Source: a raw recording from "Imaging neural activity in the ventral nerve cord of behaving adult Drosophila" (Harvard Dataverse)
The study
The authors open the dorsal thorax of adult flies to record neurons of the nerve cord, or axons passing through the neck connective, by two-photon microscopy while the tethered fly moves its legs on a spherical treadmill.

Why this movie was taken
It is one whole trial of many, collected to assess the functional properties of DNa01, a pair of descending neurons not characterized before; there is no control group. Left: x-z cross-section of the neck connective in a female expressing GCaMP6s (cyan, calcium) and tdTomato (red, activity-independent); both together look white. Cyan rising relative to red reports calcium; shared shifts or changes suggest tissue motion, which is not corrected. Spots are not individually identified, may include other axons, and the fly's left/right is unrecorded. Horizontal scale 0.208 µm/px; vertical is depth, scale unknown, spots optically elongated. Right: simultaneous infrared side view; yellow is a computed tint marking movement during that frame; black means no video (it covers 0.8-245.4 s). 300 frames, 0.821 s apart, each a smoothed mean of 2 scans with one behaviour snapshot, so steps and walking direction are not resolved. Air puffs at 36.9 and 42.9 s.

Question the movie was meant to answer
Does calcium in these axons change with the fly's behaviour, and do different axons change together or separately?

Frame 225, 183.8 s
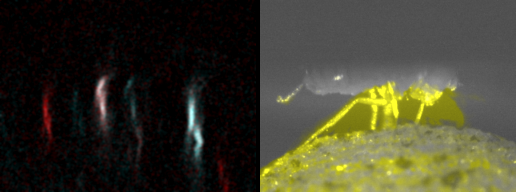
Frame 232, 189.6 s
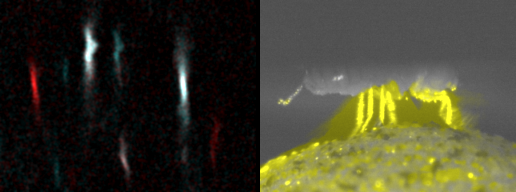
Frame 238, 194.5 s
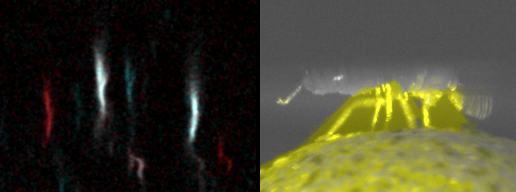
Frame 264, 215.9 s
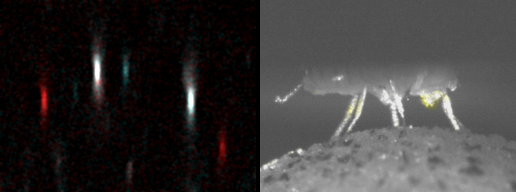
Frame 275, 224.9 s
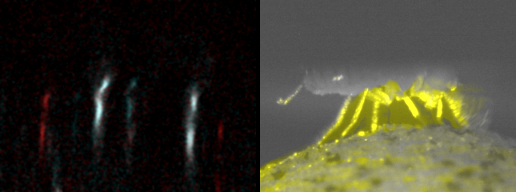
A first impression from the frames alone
One axon of the putative DNa01 pair stays quiet for seconds while its partner is strongly active during ongoing leg movement. In the frames, the far axon is GCaMP6s-rich at 181-184 s while the strongest stays tdTomato-rich for about five seconds of continuous leg movement. The split recurs at 237-242 s with both displaced copies in agreement, and reverses at 212.6 s. Between these, both are high (189-205 s) during leg movement that looks similar from the side. Shared tissue motion, a fixed slower indicator or permanently weaker drive to one side cannot explain both the reversals and the joint plateaus. Inference: the pair gets a shared walking-linked drive plus a reversible side-specific one, possibly steering. Leg movement itself does not need the strongest axon's calcium to be high.

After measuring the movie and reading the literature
Known left-right split in a steering neuron pair
In two of three flies examined, one of two matching nerve fibres running from brain to nerve cord sometimes stayed nearly quiet for about two to four seconds of leg movement while the other was active, as already reported for these neurons, which are known to signal steering.

Two things must be said first. No yaw signal is available in the decoded movie, so that these splits are turns is untested here; an attempt to read turning from streaks on the ball could not be validated. And sustained strict splits are absent from two of the three other movies.

DNa01 neurons are a left-right pair of brain cells whose axons run down the neck. The first reader saw one axon stay calcium-poor for seconds while its partner was bright, during leg movement. This is real. At 179.7-183.0 s the strongest axon stays below 0.3 of its range and its partner above 0.6, for five moving frames. Two strict reversals occur, at 27.1-29.5 and 45.1-46.8 s, making three events in this movie. The second split the reader cites, at 237-242 s, is real, but the weaker axon is then intermediate, not quiet. The reversal cited at 212.6 s is small. The joint plateau at 189-205 s is confirmed (1.15 and 1.25). Noise in the log ratio is about 0.07 against splits of about 1, and splits do not follow shift, depth or red brightness. Averaging two scans cannot make a difference lasting several seconds.

The strict event repeats in one of three other movies (eight runs, another fly), so in two of three flies. A looser rule adds the same fly's other trial; the third fly shows none.

Over the trial the axons correlate at 0.57 and their sum follows leg movement. But within movement the correlation is 0.39, and 0.09 after removing an assumed indicator decay; the other movies give 0.31, -0.01 and 0.05. The shared part is thus mostly starting and stopping, with near independence during movement, and no sign of a see-saw. The average split is no larger when moving (0.24) than still (0.23), which also counts against tying it to walking alone.

The best explanation, about 80% likely and resting mainly on print, is a shared locomotor component plus a side-specific steering one. The source paper reports it: left and right axons are not highly correlated (0.53 +/- 0.17), both are linked to forward walking, and one-sided events accompany turns to that side. Paired recordings and calcium imaging in ten flies relate the right-left difference to rotation. Only the length and count of one-sided episodes were not found in the text read, and long turns would most simply explain them. Interest is low.

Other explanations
1. Side-specific activity tied to something other than turning, such as posture or sideways motion: about 8%. For: similar split size when still; sideways velocity also accompanies A1 events.
2. Slow indicator decay or late onset on one side as the whole account: about 5%. For: A rises about 6 s after B at 177-188 s. Against: after removing a 1.5 s decay, A's estimated drive stays at 0.03-0.32 of range in frames 219-223 while B's rises from 0.76-0.78 to 1.10; splits go both ways; best lag only lifts r from 0.57 to 0.61. It can lengthen each split.
3. One spot is not DNa01: about 5%. Spots are not individually identified; untested.
4. Tissue motion, focus, or the making of the movie: about 2%. Averaging two scans and smoothing can blur and double spots and hide events under about 1 s, but cannot make a 3-4 s difference in one axon's green/red ratio; fixed contrast clips bright pixels, which were excluded. Not correlated with shift, depth or red ratio.
5. Fixed weaker drive on one side: under 1%, given two strict reversals.

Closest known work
Nearest: PMC6197219 (opened): same dataset and axons; low left/right correlation and opposite turning. Left as new: only the length and count of one-sided episodes, not given in the text read.
PMC12279373 (passages opened): paired recordings; for DNa01, rotational velocity is related to the right-left firing difference; one cell type predicts sustained low-gain steering. Differs: electrophysiology in the brain.
PMC12778575 (passages opened): DNa01 calcium imaging in 10 flies; right-left difference linearly related to rotational velocity, and summed signal compared walking versus not walking, close to the reader's proposed check.
PMC9605690 (passages opened): population imaging of descending axons; cites DNa01 turn encoding.

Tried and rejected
Ball yaw from motion-blur streaks: could not be validated, so neither supports nor refutes steering.
Tissue motion, depth and red brightness as causes: rejected.
Fixed lag between axons: rejected as the whole account.
Antagonism within the pair: large splits are rarer than in circularly shifted traces in all 4 movies (here 0.120 against median 0.343), so over whole trials the pair is positively coupled.
My first repeat count (2 of 3) used a looser rule; under the strict rule it is 1 of 3.
A second literature search found nothing closer.

